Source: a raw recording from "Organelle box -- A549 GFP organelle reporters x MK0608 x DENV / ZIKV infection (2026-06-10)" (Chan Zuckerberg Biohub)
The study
Live A549 human lung adenocarcinoma cells, each well carrying one GFP organelle marker and one mCherry virus reporter, are imaged in 3D every 6 h on a spinning-disk confocal. Wells are uninfected or infected with dengue or Zika virus, with MK-0608 (an inhibitor of viral genome replication) or its solvent DMSO.

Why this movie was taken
It is one of 16 fields of the Zika virus plus DMSO condition, to be compared with uninfected and MK-0608-treated wells. Top left: GFP-G3BP1 (stress-granule marker), maximum projection that may not span the whole cell depth. Top right: label-free phase, one plane. Bottom left: mCherry pAL17, a ZIKV translocation sensor; from general knowledge, such sensors are anchored in the endoplasmic reticulum and move to the nucleus once cut by the viral protease. Bottom right: merge, GFP green, mCherry magenta. Four frames, at 0, 6, 12 and 18 h after the first; filming began a few hours after virus was added, dose not given. 0.352 µm per pixel. Fixed contrast, gamma 0.7; bright parts can saturate. No bleaching, drift or focus correction. Cells can move, divide or detach unseen between frames.

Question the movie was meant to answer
Do the distributions of G3BP1 and the Zika sensor, and the cells' appearance, change over 18 h, and if so when and in which cells?

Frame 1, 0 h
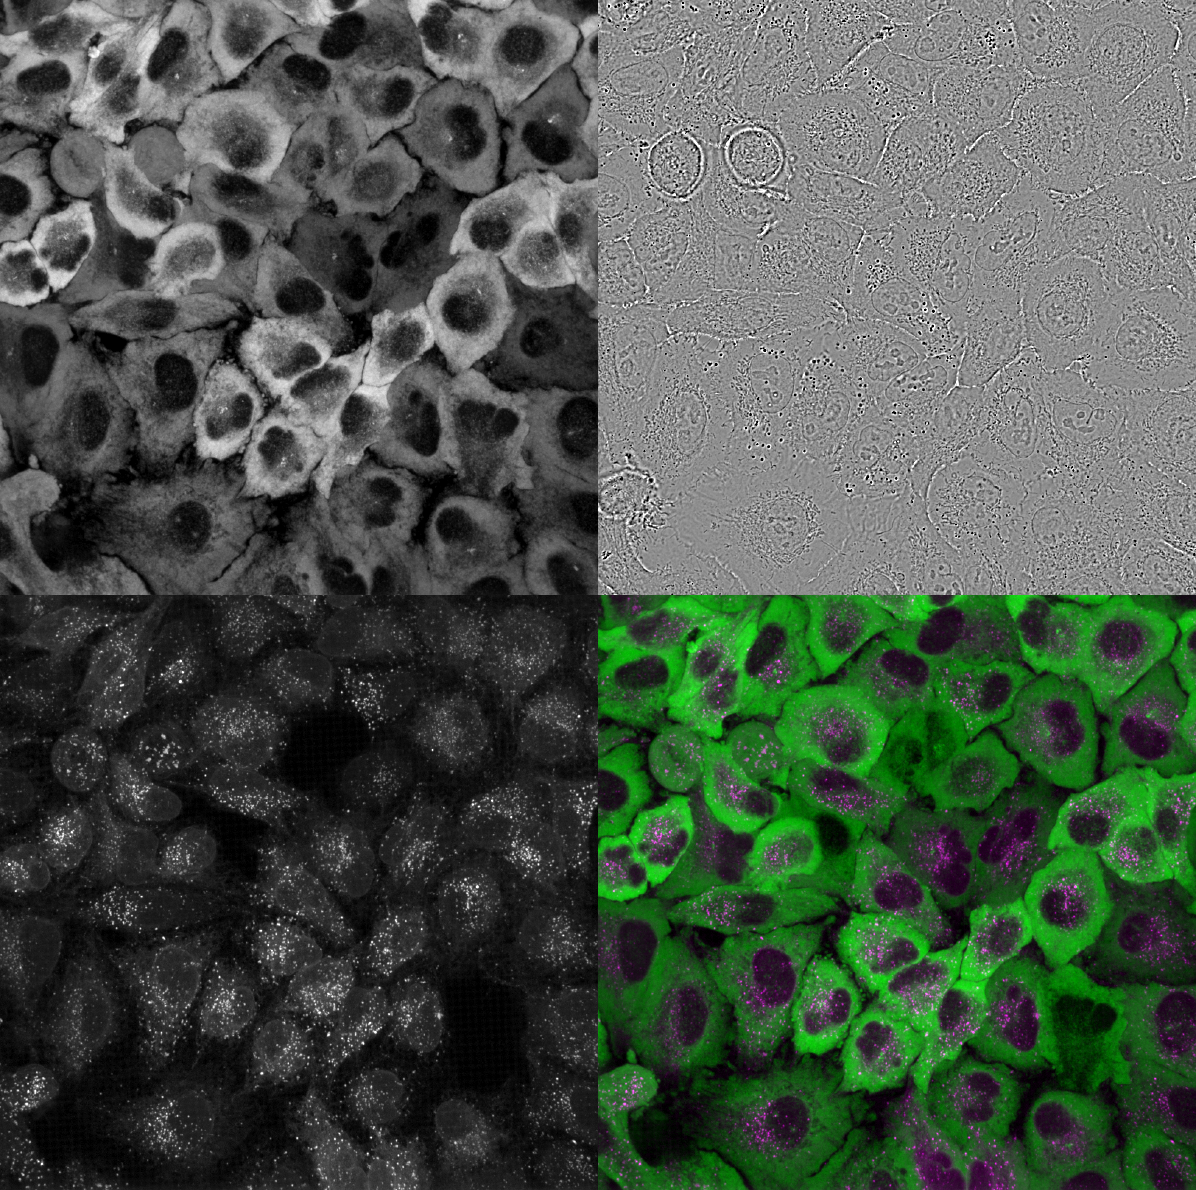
These A549 cells form a nearly confluent epithelial sheet carrying two reporters of infection. G3BP1 is an RNA-binding protein that is normally spread through the cytosol. When stress halts translation, it condenses with untranslated mRNA into stress granules, a response that flaviviruses are known from other work to suppress or divert. Zika replicates on ER membranes, where its NS2B-NS3 protease cuts the viral polyprotein. That protease should also cut the ER-anchored sensor, freeing mCherry to enter the nucleus, so nuclear signal would report viral protein production. DMSO leaves replication unblocked.

At this point the cells show no clear response to virus. G3BP1 fills the cytoplasm smoothly and leaves nuclei dark; its level varies between neighbours, probably from unequal expression. A few cells hold small specks beside the nucleus, too sparse to call a stress-granule response. The sensor is a faint cytoplasmic haze with many puncta clustered around nuclei, possibly mCherry accumulating in lysosomes. Nuclei carry only weak signal, with no obvious bright translocation, and a few cells barely express the sensor, so they cannot report infection. Most cells are spread and intact in phase; two are round with G3BP1 throughout, which fits mitosis or loosening attachment. Viral protease is probably still scarce, though infection itself cannot be excluded.

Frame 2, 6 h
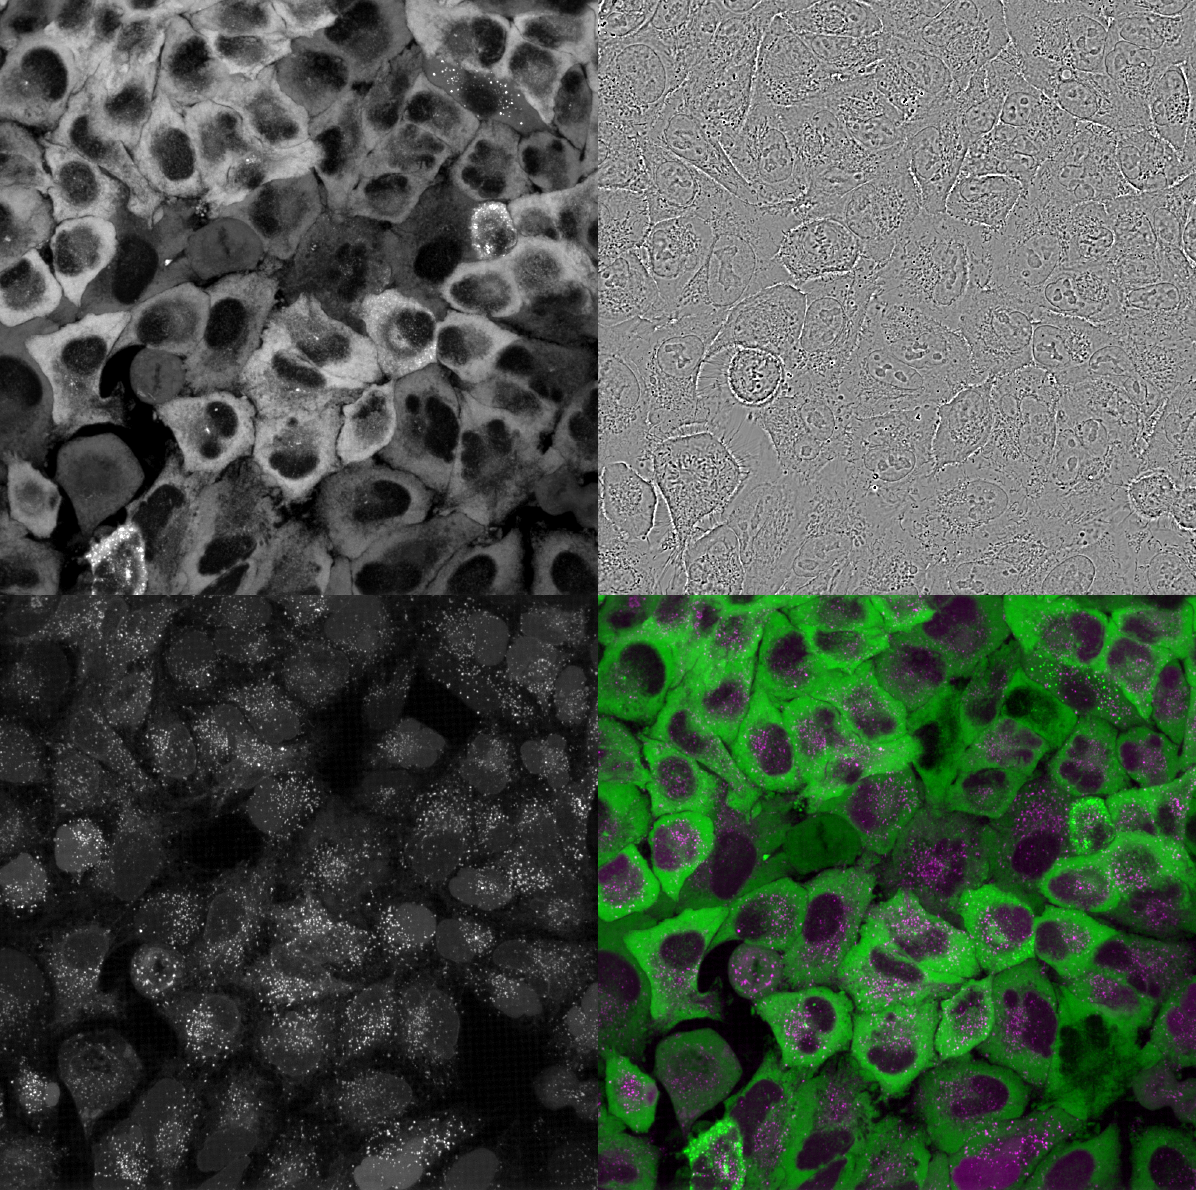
A minority of cells now condense G3BP1, while most keep it diffuse. A cell near the top right has discrete granules scattered through an otherwise dim cytoplasm, the pattern expected of stress granules, although its nucleus holds little sensor. Two compact, bright cells, one near the right and one at the lower left, hold coarser clumps, which could instead reflect cell damage or contraction. A central cell carries finer grains along its edge and a separate, faintly ringed G3BP1 focus that dents its nucleus. Zika is known to concentrate ER beside the nucleus for replication (PMC10754076), so this may be an early replication compartment, though the ordinary cell centre is possible.

The sensor has also begun to shift: several nuclei now contain a smooth mCherry signal, clearest in a cell at the bottom edge, suggesting that viral protease is cutting it. The central cell has such a nucleus, but the bottom cell keeps G3BP1 diffuse, so the two responses do not simply track each other. Infection probably advances asynchronously, though leaky sensor or unequal expression could contribute.

The sheet is still proliferating: in two rounded cells, one of them nearly lacking sensor, aligned chromosomes exclude G3BP1 as a dark metaphase bar. A larger neighbour without a clear nuclear shadow has pulled in, leaving bare gaps.

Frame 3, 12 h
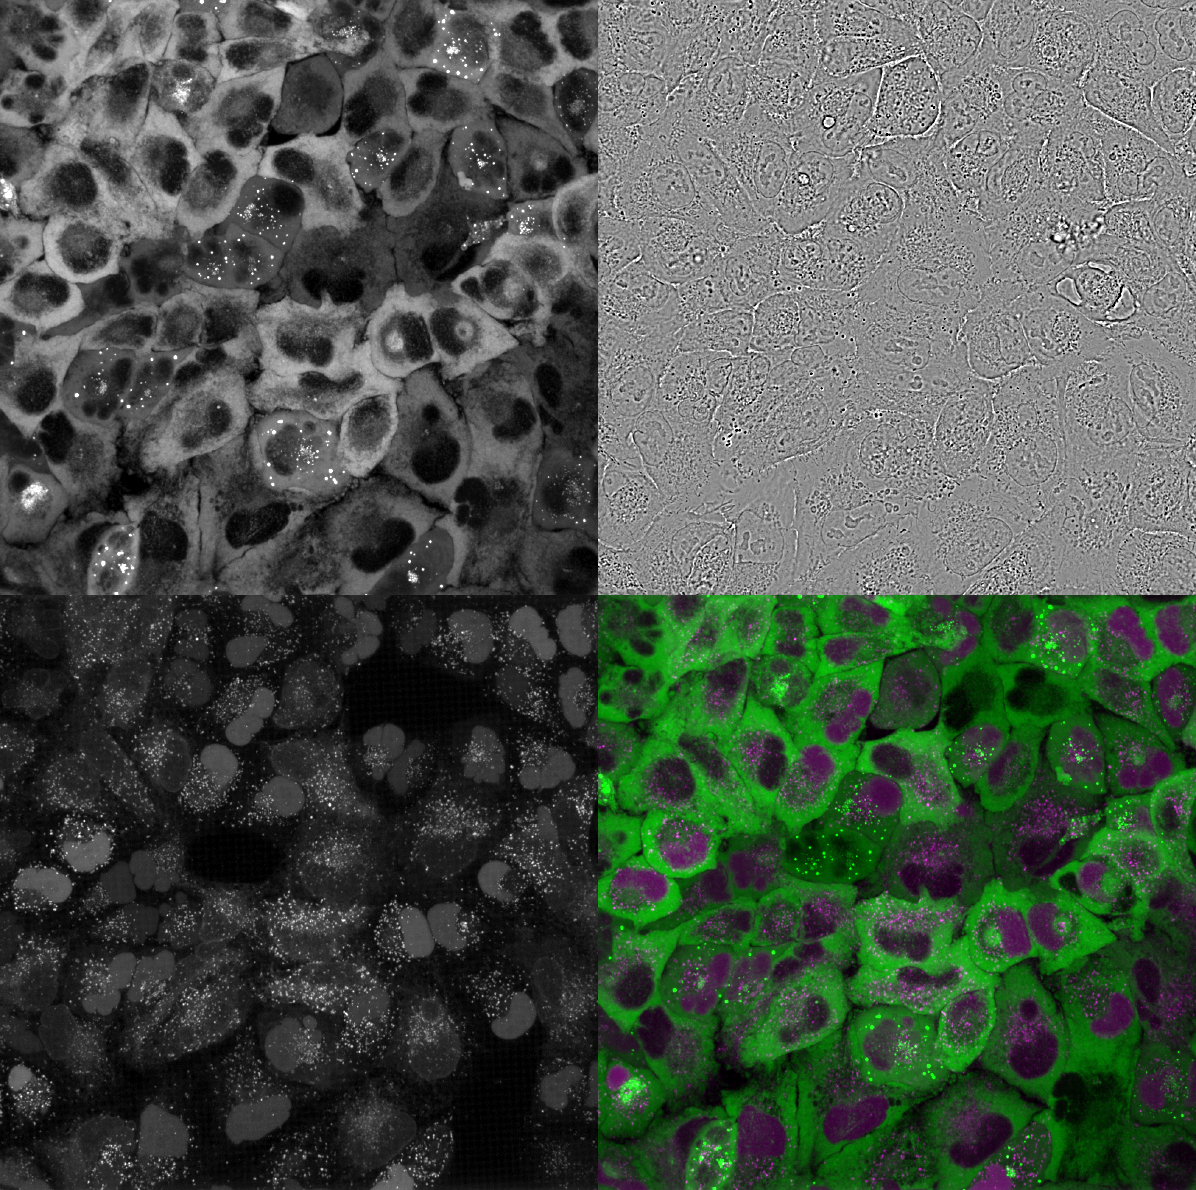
Viral protease activity now appears widespread. Many nuclei across the sheet carry smooth mCherry, brighter than at 6 h, as expected if the sensor is being cut, though some cells still lack this signal.

About sixteen cells have condensed G3BP1 into round peripheral granules plus finer perinuclear clusters. Their remaining cytosol looks dim, suggesting recruitment from the diffuse pool. Most granular cells have sensor-filled nuclei, yet roughly half of the clearly filled nuclei belong to granule-free cells. Infection may therefore permit granules without ensuring them; in Huh7 cells only a minority of Zika-infected cells form them (PMC6613768).

The central cell has lost its edge grains but keeps its perinuclear focus, and its neighbour now has one too, both beside mCherry-filled nuclei. Similar foci dent nuclei in at least two other cells, and some sensor-filled nuclei are already crescent-shaped, as if remodelled ER were pressing on them.

The compact cell at the right has apparently fragmented, favouring damage there. The lower-left one probably survives, its clumps now resolved into round granules, which favours stress. The lower-left metaphase cell is replaced by two adjoining granular cells, probably its daughters. Granular cytoplasm lacking sensor, which cannot report protease, occupies the place of the other, sensor-poor metaphase cell and is probably its progeny. The bare gaps have largely closed.

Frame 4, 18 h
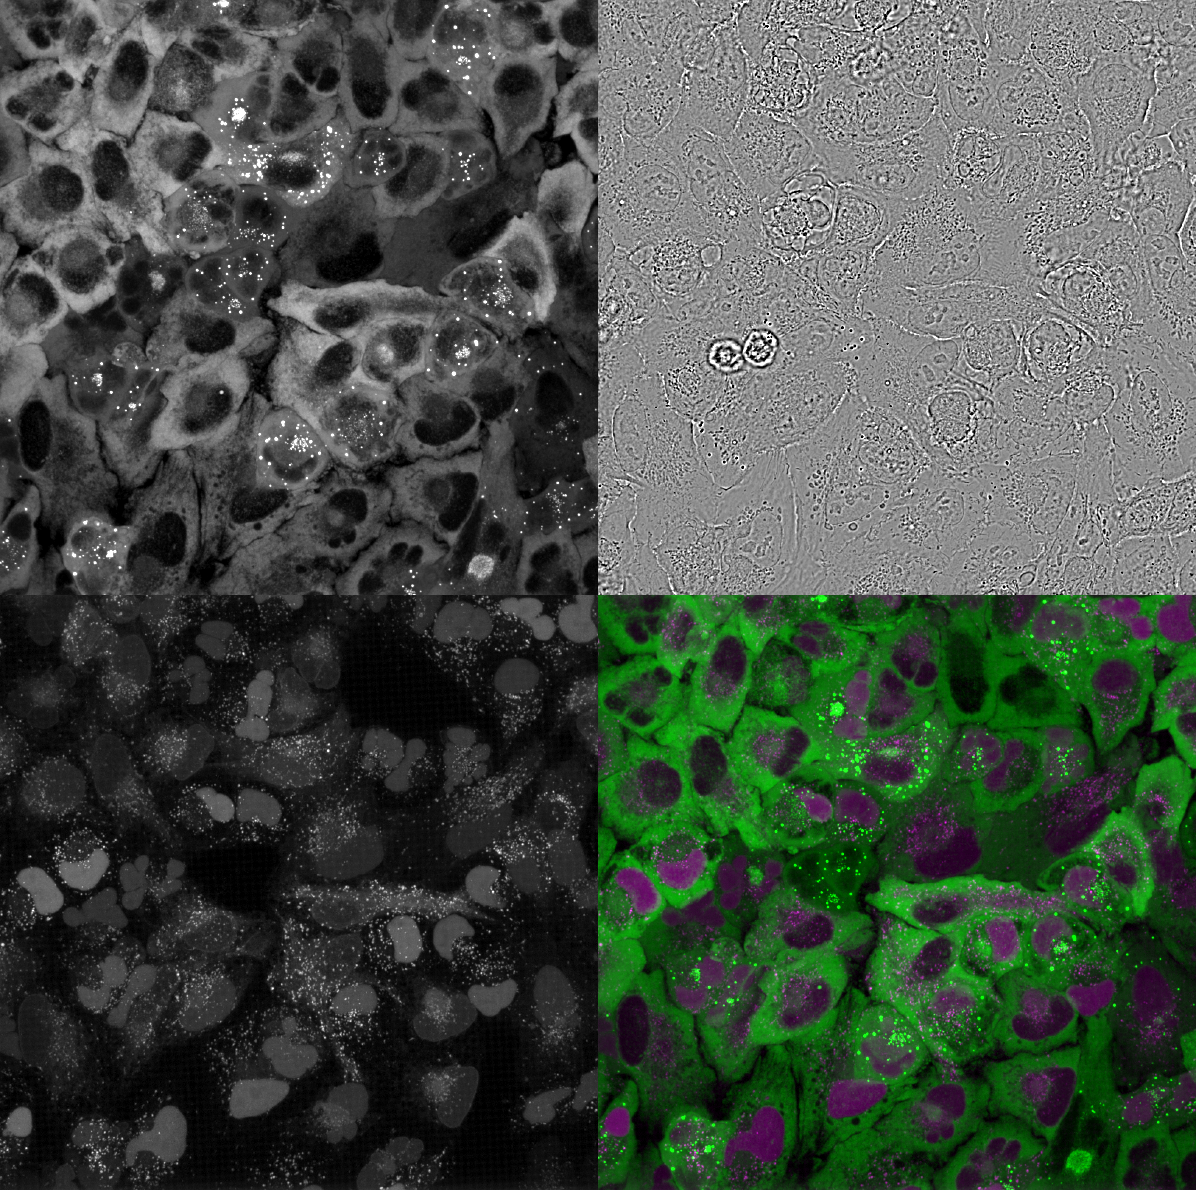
The stress response keeps spreading, now into more cells that already report viral protease. The central pair have diverged: one keeps its perinuclear G3BP1 focus, whereas its neighbour has replaced the ring with peripheral granules and a bright cluster beside its indented nucleus. Sensor-filled nuclei in both by 12 h argue that protease activity can precede granules. In other A549 cultures Zika raises phospho-eIF2α late, after 12 h of infection, through PKR (PMC10653888); this could explain the lag, but the cause is not visible here.

The granular cell below the pair still has granules, as does the sensor-dark patch, suggesting persistent or repeated stress; a cell beside the former has newly formed finer grains.

The cleaved sensor keeps accumulating. Nuclei that could be followed from 12 h are typically about a quarter brighter, and more nuclei stand out, while the cytoplasmic haze fades, as expected if the ER-bound pool is being spent. Two bright nuclei at the left edge have bent further into crescent or kidney shapes around cytoplasm, consistent with expanding remodelled ER.

The sheet mostly survives, but its cells look less healthy. Several infected-looking cells have coarse, rounded bodies, some bordered by clear bulges, a form seen in only one cell at 12 h. A pair of small, dense, round bodies, about 10 µm across, suggests dying cells or fragments.

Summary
Zika builds remodelled ER to copy its RNA, and its protease should release the ER-anchored sensor into the nucleus. G3BP1 marks a different event: when translation stalls, it condenses with untranslated mRNA into stress granules. In this A549 sheet, G3BP1 was almost entirely diffuse at 0 h and the sensor formed haze and puncta. By 6 h a few cells had granules or clumps, several nuclei held smooth mCherry, and a central cell had a G3BP1 focus denting its nucleus. By 12 h nuclear sensor was widespread, some nuclei were crescent-shaped, and about sixteen cells had granules. Most of these, including the probable daughters of a dividing cell, also had sensor-filled nuclei. In a central pair, nuclear sensor was present by 12 h and one cell gained peripheral granules by 18 h. By 18 h granules had spread further, nuclear sensor had brightened while cytoplasmic haze faded, and several cells had become coarse and rounded. The sheet largely persisted, with scattered dying cells or fragments and some division.

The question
Largely answered. Both reporters redistribute: the first changes show at 6 h, they are clear at 12 h, and they strengthen by 18 h. Nuclear sensor appears in many cells and G3BP1 granules in a smaller subset. Most granular cells have nuclear sensor, but many sensor-positive cells keep G3BP1 diffuse, and sensor-dark cytoplasm can hold granules. Nuclei deform from 12 h, and some cells coarsen, round up or fragment. The six-hour gaps hide exact onset and make tracking uncertain.

Comparison fields support infection as the cause. A second field of this well changes on the same schedule. One uninfected field with DMSO and one with MK-0608 show no comparable granules or widespread nuclear sensor through 18 h, arguing against imaging stress or a leaky sensor. With Zika plus MK-0608, one field stays quiet to 18 h. Another is quiet at 12 h but has granules and filled nuclei at 18 h, so the drug appears to delay the response, not always prevent it. These few fields come from one well per condition, so the size of the effect remains open.

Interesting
1. A G3BP1 focus, often ringed, dents the nucleus of the central cell from 6 h, of its neighbour at 12 h, and of several other cells by 12–18 h. Similar foci appear in a second field of the well, with no clear match in the uninfected DMSO field at 12–18 h. Zika gathers ER into perinuclear replication compartments (PMC10754076), and G3BP1 has been isolated with its replication complexes (PMC6613768), so the focus may mark one, though an aggregate or the cell centre is possible. Moderate confidence in the structure, low in its identity. Test: stain for dsRNA, NS3 and a centrosome marker, with and without MK-0608.

2. Sensor-positive neighbours differ: some form granules, others do not. Viral load, PKR activation or G3BP1 level could set the threshold; in A549 cells Zika-induced eIF2α phosphorylation depends mainly on PKR (PMC10653888). High confidence in the heterogeneity, low in its cause. Test: image every 10–15 minutes, then stain the same cells for phospho-eIF2α and viral RNA; inhibit or delete PKR.

3. The sensor's cytoplasmic haze fades by about a quarter between 0 and 18 h here, but holds steady or rises in the uninfected fields. Cleavage may deplete the ER-bound supply, or translation may fall. The dimming of individual puncta is less telling, because uninfected puncta dim almost as much, probably through bleaching or focus drift. Moderate confidence in the haze loss, low in its cause. Test: use a cleavage-resistant sensor and measure new protein synthesis, with a lysosome marker for the puncta.

